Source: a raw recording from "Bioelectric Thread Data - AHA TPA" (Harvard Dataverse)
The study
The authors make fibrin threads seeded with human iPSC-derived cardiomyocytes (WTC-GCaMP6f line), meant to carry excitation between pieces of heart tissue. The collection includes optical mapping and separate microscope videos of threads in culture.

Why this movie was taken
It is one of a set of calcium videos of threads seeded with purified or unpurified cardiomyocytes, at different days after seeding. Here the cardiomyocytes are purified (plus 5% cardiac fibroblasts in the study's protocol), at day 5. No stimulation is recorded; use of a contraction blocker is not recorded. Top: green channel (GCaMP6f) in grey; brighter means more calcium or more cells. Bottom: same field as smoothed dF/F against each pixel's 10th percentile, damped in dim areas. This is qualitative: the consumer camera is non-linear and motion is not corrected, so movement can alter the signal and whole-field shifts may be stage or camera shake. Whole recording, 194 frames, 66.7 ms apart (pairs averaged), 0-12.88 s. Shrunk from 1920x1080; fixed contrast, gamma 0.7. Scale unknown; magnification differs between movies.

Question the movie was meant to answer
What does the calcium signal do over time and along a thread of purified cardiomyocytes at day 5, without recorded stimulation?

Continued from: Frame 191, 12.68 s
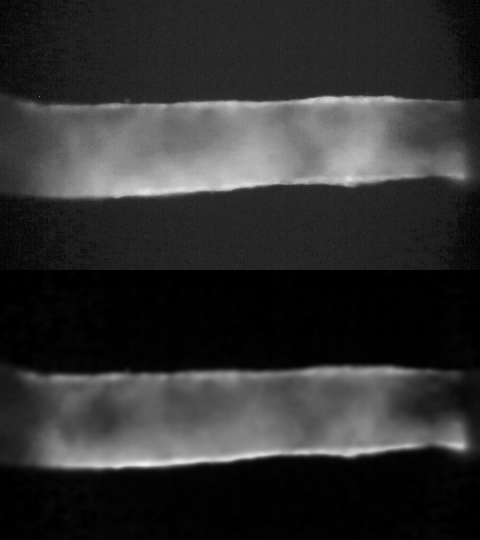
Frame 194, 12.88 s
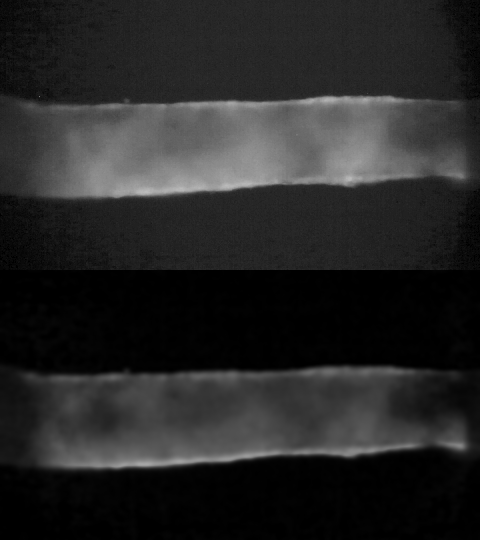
The cardiomyocytes are still clearing calcium from the second beat when the recording ends. dF/F falls in every frame to 12.88 s, about 0.7 s after the peak, yet stays above rest. Removal by SERCA and the sodium-calcium exchanger is probably still under way, so full recovery is seen only for the first beat. The end opposite the resting-bright patch is furthest along and the patch lags, with no rebound. The margins barely move, so this fall is mainly calcium; they remain offset from rest, which accounts for the excess on one of them.

The marginal site keeps brightening while the adjacent cells dim, confirming a rise of its own outside the thread's beat.

Overall, this day-5 thread fired twice in 12.88 s without recorded stimulation, each time as a slow transient that started nearly simultaneously along the visible segment but decayed at different rates in different places. This supports electrical coupling and probably spontaneous activity, but conduction velocity, direction and rhythm regularity remain unresolved.

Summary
This thread is a fibrin cable carrying human iPSC-derived cardiomyocytes. In such cells an action potential admits calcium through L-type channels, triggers sarcoplasmic reticulum release and can pass on through gap junctions; SERCA and the sodium-calcium exchanger then remove the calcium. GCaMP6f reports this cycle with some lag.

The cardiomyocytes rested for over 4 s, then fired together between 4.14 and 4.27 s. Calcium climbed slowly to a peak at about 4.94 s, fell by nearly half between 5.41 and 5.67 s, and was at rest along most of the thread by 6.94 s. After a long diastole they fired again between 11.41 and 11.55 s, peaked at about 12.21 s and were still clearing calcium at 12.88 s. In both beats the segment shifted about 2% of its width to one side, swung back past its resting position during the decline, and in the first beat, seen whole, settled by about 6.2-6.4 s. This repeated, beat-locked movement is probably contraction, including pulls from elsewhere on the thread. One marginal site ran its own calcium cycle: it was fading at 0-0.6 s, rose at about 2.6 s and 7.6 s, and was rising again from about 12.5 s, without recruiting its neighbours.

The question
The movie answers this partly. Over time, the answer is clear: two slow transients lasting over 2 s (the first seen whole), with onsets about 7.3 s apart, equivalent to roughly 8 beats per minute. The rest frame (0.00 s), first peak (4.94 s), recovery (6.41-6.94 s) and second onset (11.55 s) show this. One interval cannot establish a rhythm, and spontaneity is probable, because no stimulus was recorded.

Along the thread, the visible segment starts to rise within about one frame, which supports electrical coupling. Direction, velocity and pacemaker remain unresolved, because any front crosses faster than these frames resolve. Recovery is not uniform: in both beats one end decays earliest and the cells around the resting-bright patch latest. The movie does not isolate the effects of purification or day 5; the day-3 and day-7 purified threads and the day-5 unpurified thread also fire slowly rising, widely spaced transients.

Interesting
1. A marginal site, probably a living cell or small cluster, cycles calcium about every 5 s, each rise lasting about 2.6 s, out of step with the beats. It may be a poorly coupled cardiomyocyte or a non-myocyte releasing stores. Confidence that it is independent: high; cell type: low. Test with troponin, vimentin and connexin-43 staining of the same site, and ryanodine- or IP3-receptor block.

2. The cardiomyocytes take about 0.75 s to reach peak calcium in both beats. Few T-tubules, a prolonged action potential, cool medium or firing spread through depth could explain this. Confidence in slowness: high; cause: low. Test with simultaneous voltage and calcium imaging at 37 °C, with a contraction blocker and a faster camera.

3. Cells around the resting-bright patch rise proportionally less than their neighbours and clear calcium more slowly. At 6.41 s they keep about 10% of their peak, against about 3% in equally bright regions, while the opposite end reaches half its peak roughly 0.2 s before the patch in both beats. Action potential duration, calcium removal or depth of cells may differ locally. Confidence in the pattern: moderate to high; meaning: low, given camera non-linearity. Test with ratiometric calcium and voltage imaging on a linear camera and caffeine-induced store release.

